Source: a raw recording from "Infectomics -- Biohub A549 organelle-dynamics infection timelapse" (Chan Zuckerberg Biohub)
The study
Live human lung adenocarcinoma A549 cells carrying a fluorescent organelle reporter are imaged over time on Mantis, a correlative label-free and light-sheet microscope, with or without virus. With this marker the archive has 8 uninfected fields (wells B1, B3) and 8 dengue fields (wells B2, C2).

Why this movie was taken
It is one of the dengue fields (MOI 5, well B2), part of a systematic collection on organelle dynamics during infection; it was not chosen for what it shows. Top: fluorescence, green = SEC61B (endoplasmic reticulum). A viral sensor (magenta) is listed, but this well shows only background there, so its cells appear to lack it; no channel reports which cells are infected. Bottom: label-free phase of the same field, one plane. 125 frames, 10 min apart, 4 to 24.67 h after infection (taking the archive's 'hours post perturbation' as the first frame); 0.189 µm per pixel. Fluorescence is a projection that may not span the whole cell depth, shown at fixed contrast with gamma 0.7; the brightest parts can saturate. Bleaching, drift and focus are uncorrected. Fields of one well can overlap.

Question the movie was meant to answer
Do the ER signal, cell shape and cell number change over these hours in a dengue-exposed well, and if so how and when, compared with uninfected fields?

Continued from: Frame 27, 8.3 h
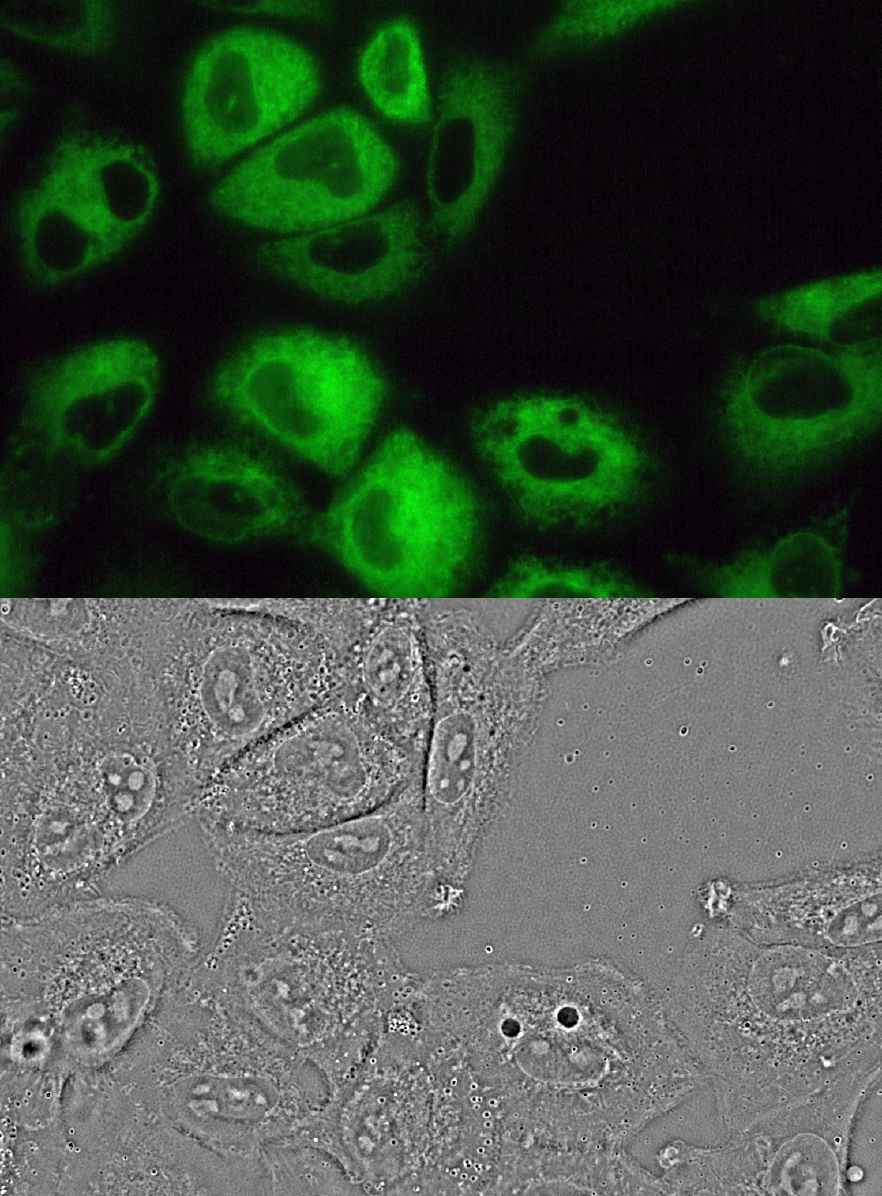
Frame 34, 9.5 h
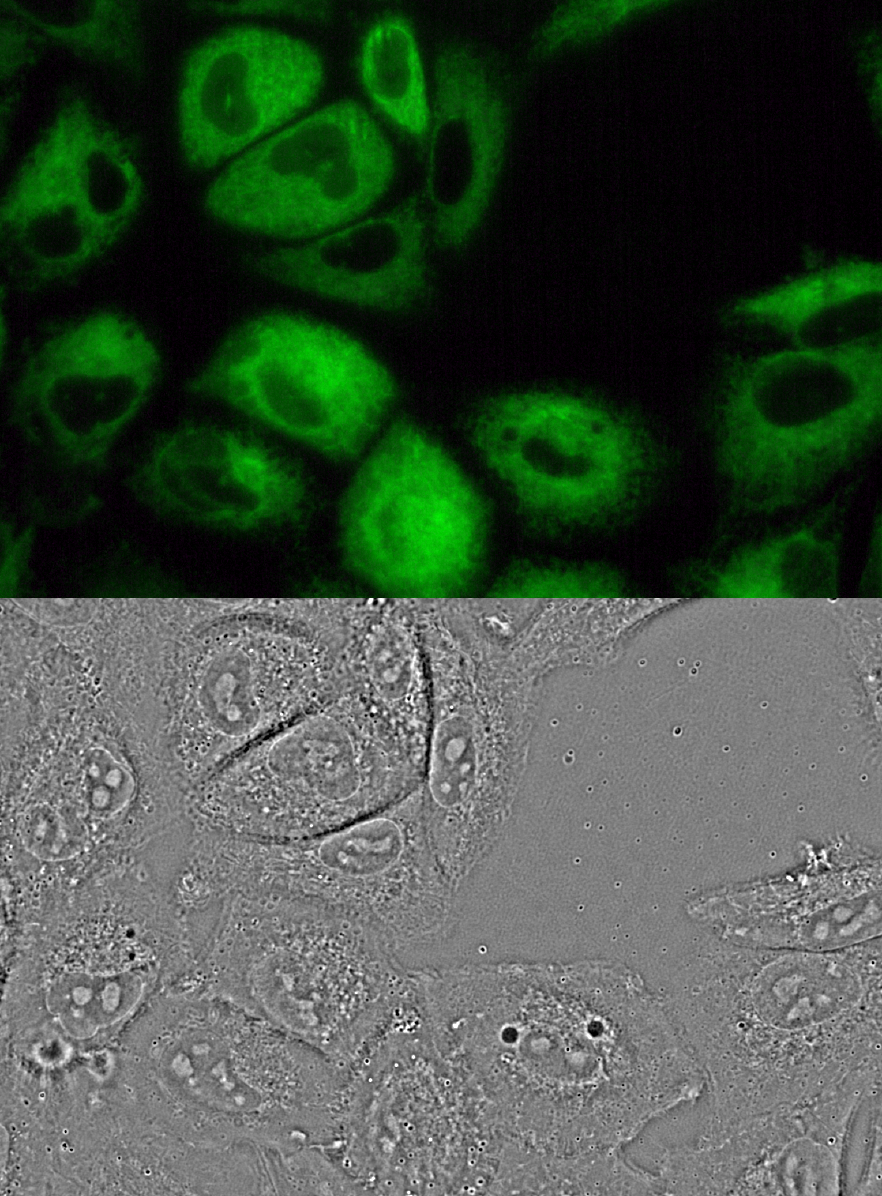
The lower-left cell is becoming polarised again: its nucleus moves off-centre and tilts while ER gathers on the side facing the bright central cells. This cell had carried a one-sided ER cap from about 6 to 7.2 h and had spread it round the nucleus by 7.5 h. A new SEC61B patch appears above the nucleus around 8.7 h, lies beside it by 9.0 h and persists to 9.5 h. Phase shows granules crowding into the same region, so focus alone is unlikely. Nuclear repositioning around the centrosome is a probable cause. A one-sided ER mass can thus disperse and re-form in one cell within about two hours; early dengue remodelling is possible, but similar masses at 4 h argue against treating it as specific.

The second macropinocytic vacuole shrinks abruptly between 8.5 and 8.7 h, then drifts away from the first, consistent with maturation and transport. At left, spreading lamellae nearly close the bare gap. The upper spindle cell flattens and extends its tip as ruffles shift to its flank.

A SEC61B-channel fragment over bare substrate at 9.0 h is gone by 9.2 h, so it is floating debris. No division or clear death occurs.

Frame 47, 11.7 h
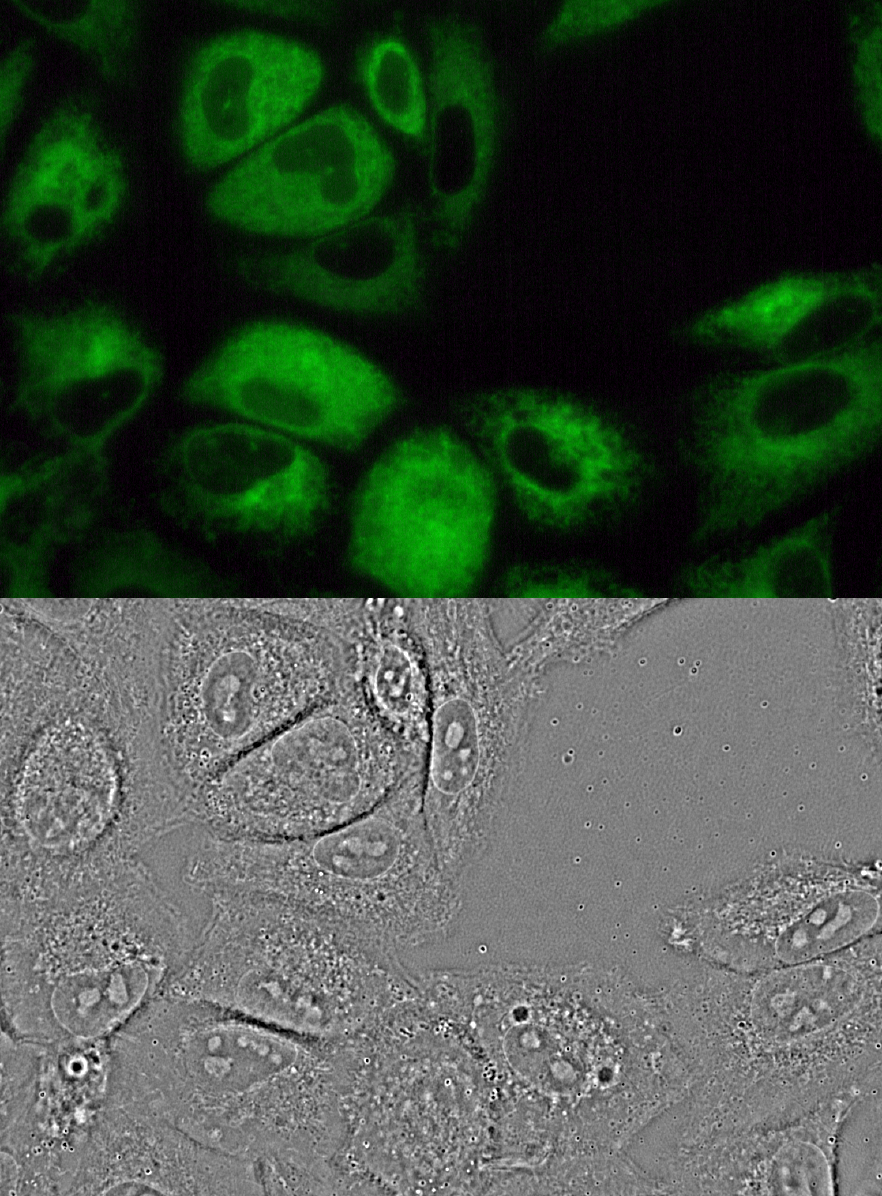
Several cells now separate nucleus and cytoplasm, making one-sided ER masses more common. The lower-left cell and bright central cell have moved their nuclei toward their shared border, where a dark phase seam develops. In the former, dense SEC61B gathers opposite that border, fitting continued polarisation, perhaps with the cells thickening where they press together.

The macropinocytic cell keeps both vacuoles, but its ER becomes coarser from 11.0 h, with dark gaps and a brighter perinuclear mesh by 11.3 h. Prominent phase granules suggest crowding by endosomes, lysosomes or lipid droplets. Neighbours change less, so focus alone is unlikely; early dengue remodelling is possible but unproven.

The binucleate cell's granular centre gathers into a dome while its lamella stays spread. The small upper cell contracts around a rounder nucleus; stress or early rounding could explain this, but neither cell has divided or clearly died.

The body that drifted in at lower left from 6.8 h has settled: it has stayed beside the left cell since about 8 h and now resolves as a granular patch with faint nearby SEC61B, probably a remnant of a dead cell that stuck there.

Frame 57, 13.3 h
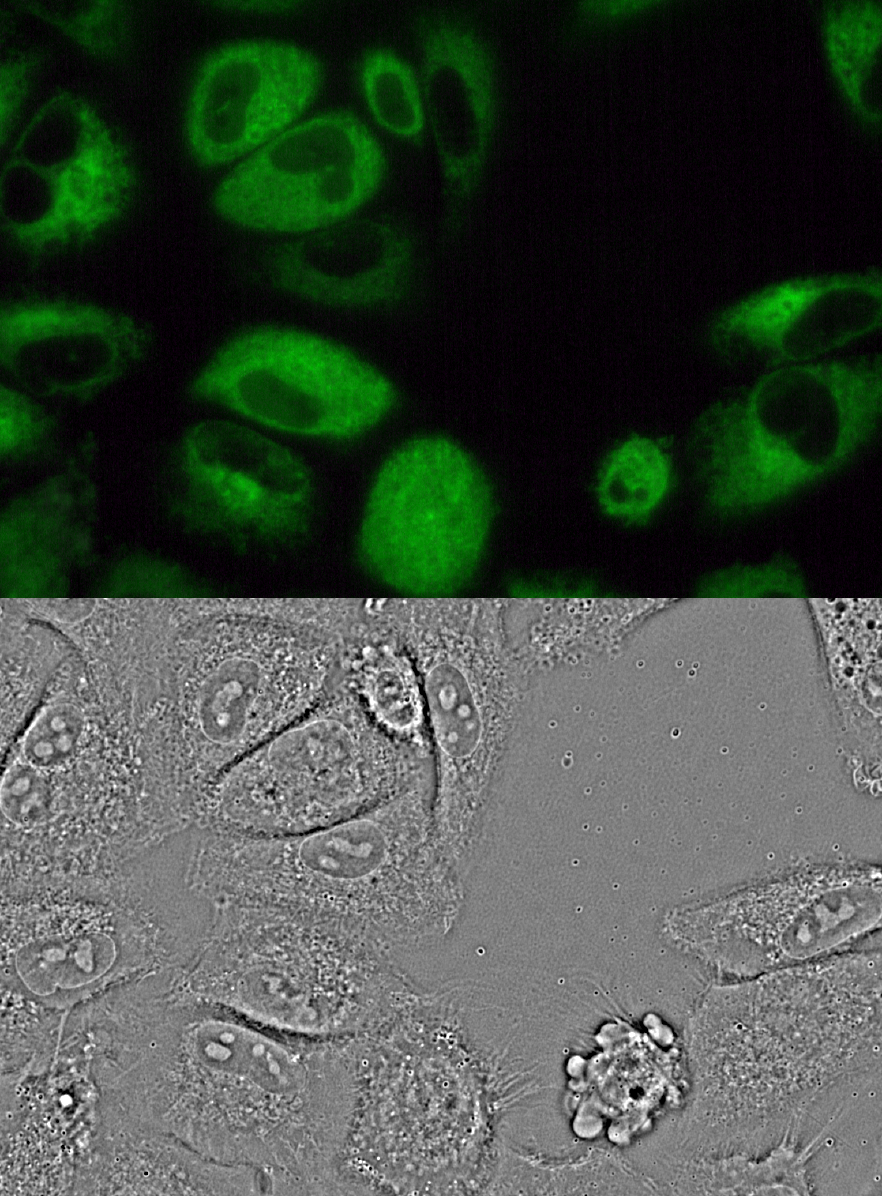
The macropinocytic cell has collapsed, making this the first probable death in the field. It stays spread, with nucleoli and both vacuoles visible, until 13.2 h; by 13.3 h it is a detached-looking ball covered in large blebs, so the collapse took under ten minutes. Its SEC61B signal shrinks into a compact core with dark gaps and is weak or absent in most blebs. Thin fibres now fringe the vacated substrate, probably torn adhesions and retraction fibres. Actomyosin contraction during apoptosis fits best, since mitotic rounding is usually smoother, but no death marker confirms it. In the preceding hour its large ER gaps had closed into a finer mesh with one dense mass beside the nucleus, and its SEC61B had dimmed by about 30% while neighbours changed little. The earlier coarsening was therefore not a steady slide into death, although the cell's ER was still changing. Dengue, imaging stress and spontaneous death all remain possible.

The binucleate cell instead recovers: its dome flattens from about 12.5 h, revealing two separate nuclei and reticular ER, so that thickening was reversible. The small upper cell remains contracted without blebbing apart. A heavily vacuolated cell enters at upper right, while most other cells keep intact envelopes and ER.

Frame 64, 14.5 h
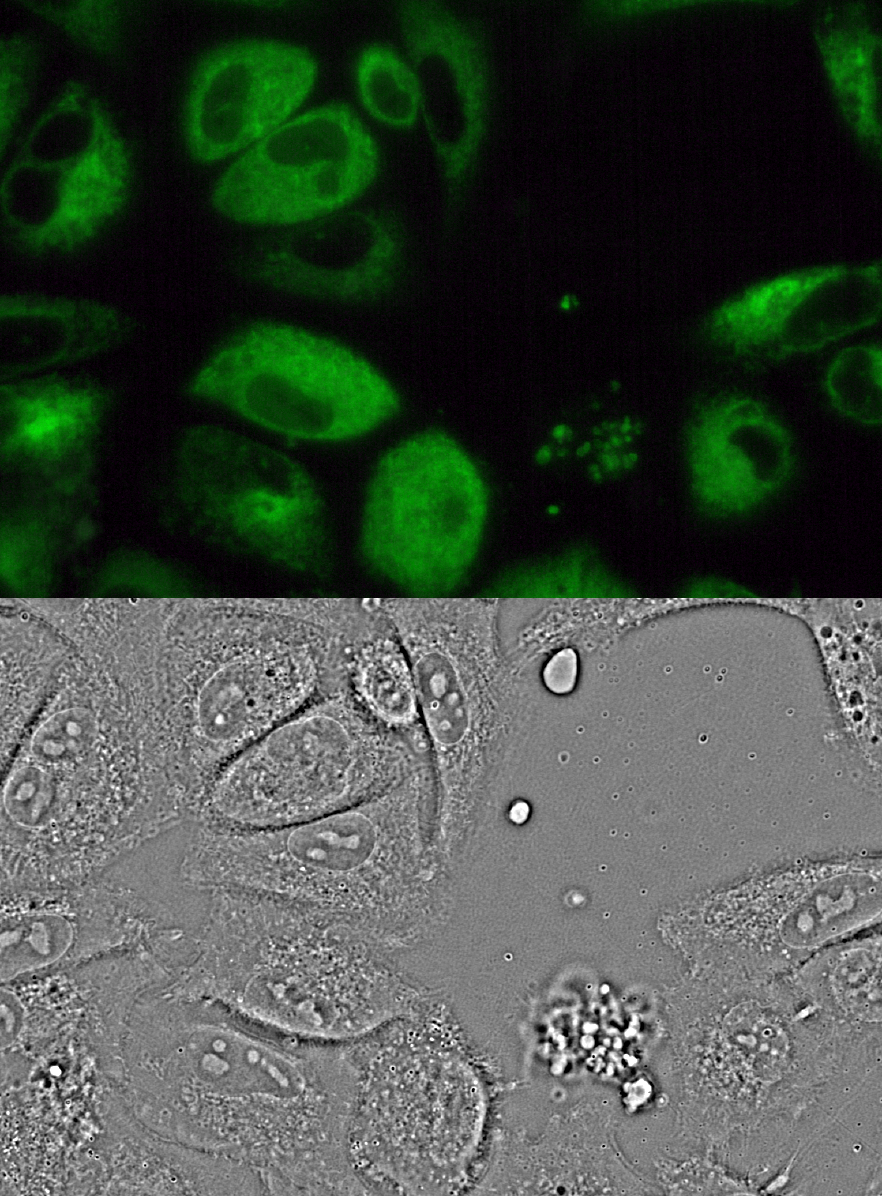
Two neighbouring cells take opposite paths: the macropinocytic cell breaks apart while the large cell beside it divides, the first division seen here. From 13.5 h the dying cell's blebs become a cluster of separate bodies, many now carrying SEC61B, so ER is being partitioned into fragments. Some bodies detach from 14.2 h, and the larger drifting ones lack detectable SEC61B. This strengthens the apoptosis reading, though dengue remains only one possible cause.

The neighbour retracts by 13.5 h and becomes a smooth ball by 13.7 h, when a narrow SEC61B-free band, matched in phase, fits a metaphase plate with ER displaced around the chromosomes. It has split by 14.0 h. SEC61B-lined nuclei then round up, nucleoli reappear and the daughters respread unevenly, with a short bright bar between them that is probably the midbody. Mitotic machinery and ER-derived envelope reassembly therefore still work in this cell, whose infection status is unknown. Most other cells keep their ER organisation.

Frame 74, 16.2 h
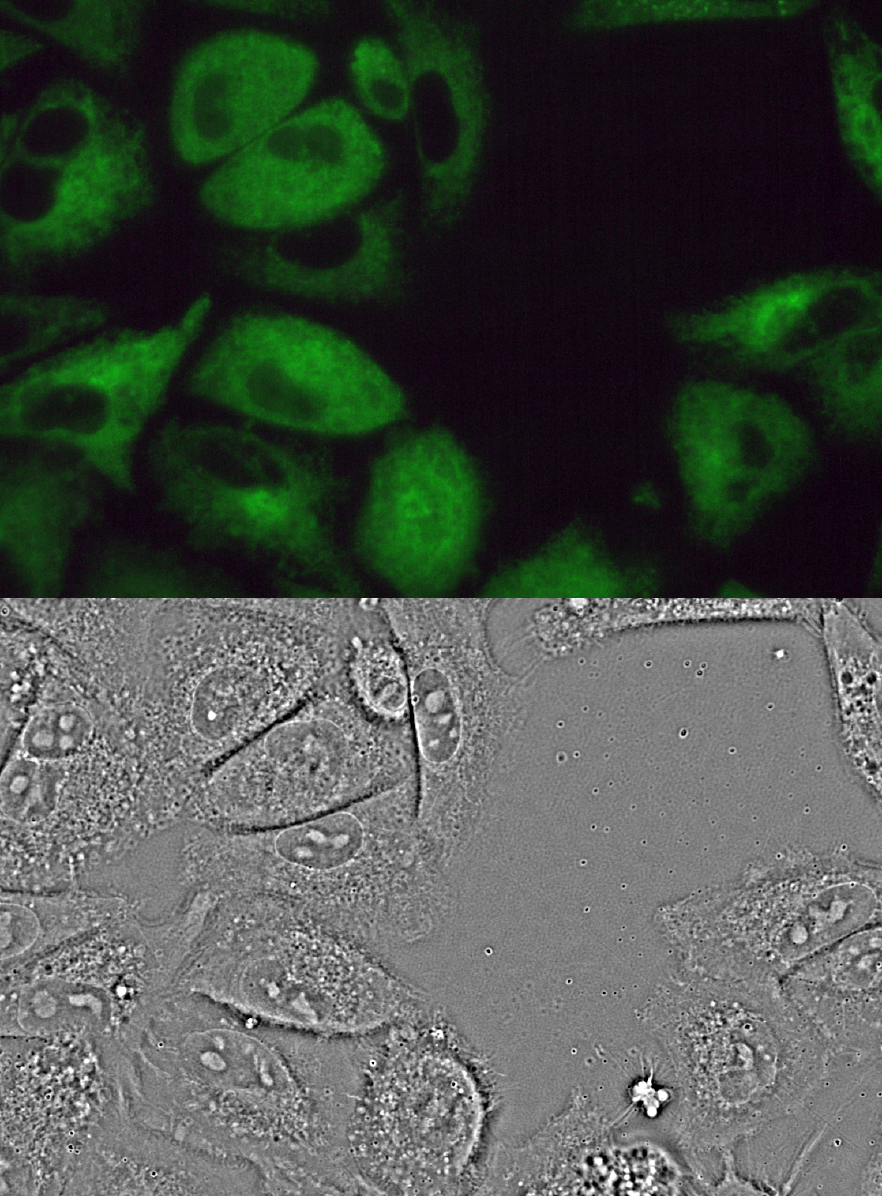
The cell at the left edge crawls into the gap between its neighbours, redistributing its ER as it goes. Through 15.3 h a dense SEC61B mass lies ahead of the nucleus. By 15.7 h the mass has spread into a broad wedge and the nucleus has followed it inward. The leading edge then draws out a narrow process with SEC61B reaching close to its tip by 16.2 h. The lower-left cell keeps its dense mass throughout, so defocus alone cannot explain the dispersal. Microtubule-based ER transport and flattening of a thick region probably both contribute. Dense ER masses can therefore be transient, which weakens any reading of them as viral factories.

The apoptotic bodies move onto the lower cell's margin as their SEC61B signal fades, perhaps through degradation or defocus; engulfment is not shown. A small cluster stays tethered by thin fibres.

The daughters have respread with intact nuclei, and the presumed midbody is no longer evident, consistent with completed abscission. Most other cells keep their ER layout, with no new death or division.

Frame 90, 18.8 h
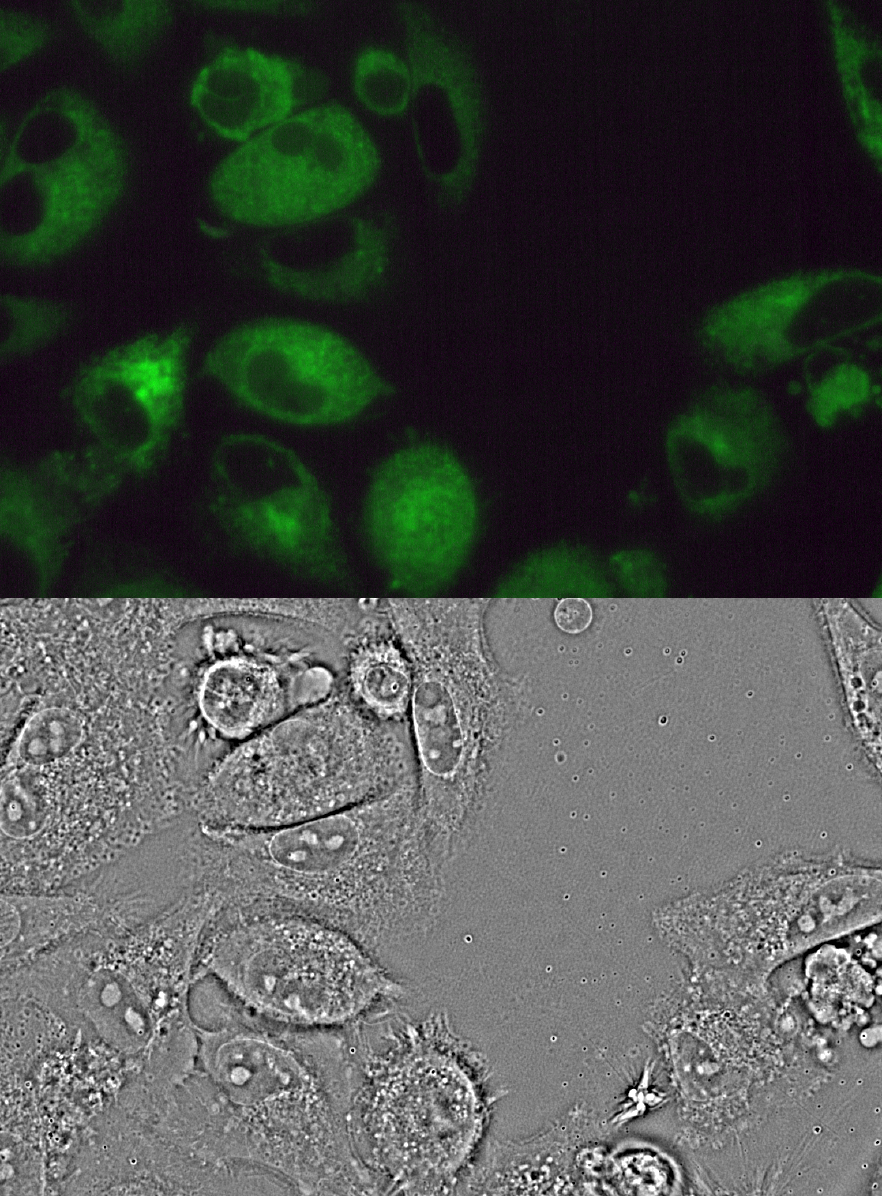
Cell death is now spreading beyond the first casualty and reaches one of the new daughters. The daughter nearer the field edge, spread with a clear nucleus at 18.5 h, is a blebbing mass by 18.7 h, under five hours after its birth, and most of its blebs carry some SEC61B. Ten minutes later the upper partner of the bright pair, spread until then, collapses into a blebbing ball. SEC61B still rings a rounded nuclear space, which argues against mitotic rounding and fits apoptotic contraction, while at least one large bleb carries little signal. Near-simultaneous deaths could reflect dengue cytopathology or cumulative imaging stress; without an infection marker, neither is established.

The first casualty's fragments, lodged at the lower cell's margin, draw together by about 17.5 h into one smooth-edged ball that holds SEC61B, so its scattering was partly undone; engulfment is not shown.

The left cell withdraws its narrow process by 17.0 h and rebuilds a dense, coarse SEC61B mass beside its nucleus, growing through 18.3 h. Its lamella stays spread, so polarity-linked ER gathering is likely. The central cell draws its ends into points from 18.0 h, and its lower neighbour has become a dome fringed with fibres; both suggest retraction. Most survivors retain nuclear envelopes and nucleoli.

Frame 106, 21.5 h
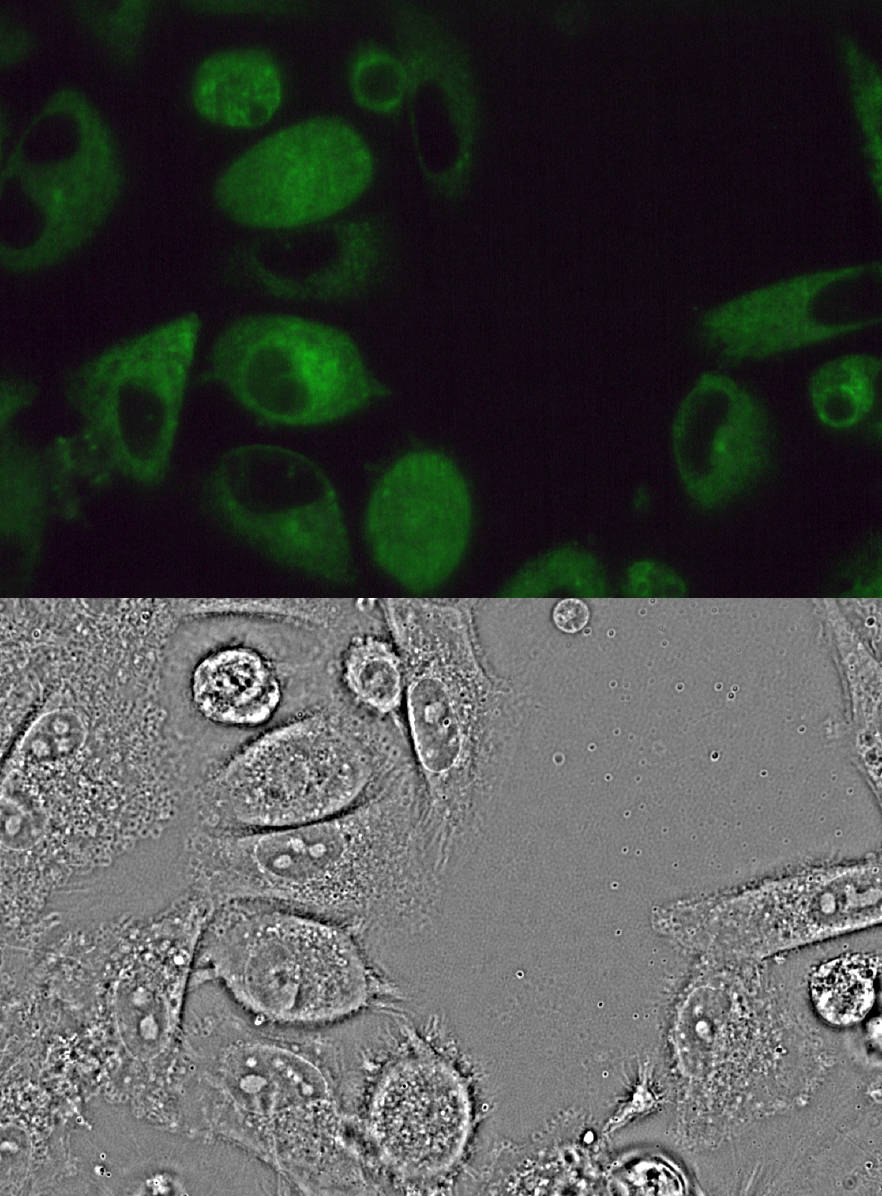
The two newly dying cells have stopped breaking apart and settled into compact balls. The upper one blebs violently, with small SEC61B-bearing blebs covering it by 19.3 h and a spiky outline at 20.2 to 20.7 h; it then tightens by 21.0 h and is smooth and granular by 21.5 h. Blebbing probably ended as contractility failed. Retained SEC61B says only that ER membrane remains, not that the cell is alive. The daughter cell's cluster likewise yields a ball whose SEC61B rings a dark space, perhaps a shrunken nucleus or vacuole. The first casualty's fragments also ended as a ball, so blebbing followed by compaction is the common course here.

The upper ball's surviving partner now holds a cluster of dark, fluid-like vacuoles beside its nucleus. They are plain from 19.0 h, leave a gap in SEC61B between about 19.3 and 20.7 h, and are hard to find by 21.5 h, so macropinocytic or stress vacuoles can come and go without killing the cell.

The left cell's coarse ER mass, which might have been a pre-death sign, disperses between about 19.7 and 21.0 h while the cell stays attached, so that feature does not predict death. The central cell keeps its ER patch and pointed ends without collapsing. SEC61B dims across many cells, as it does in uninfected fields, so bleaching is likely. No further death or division is clear.

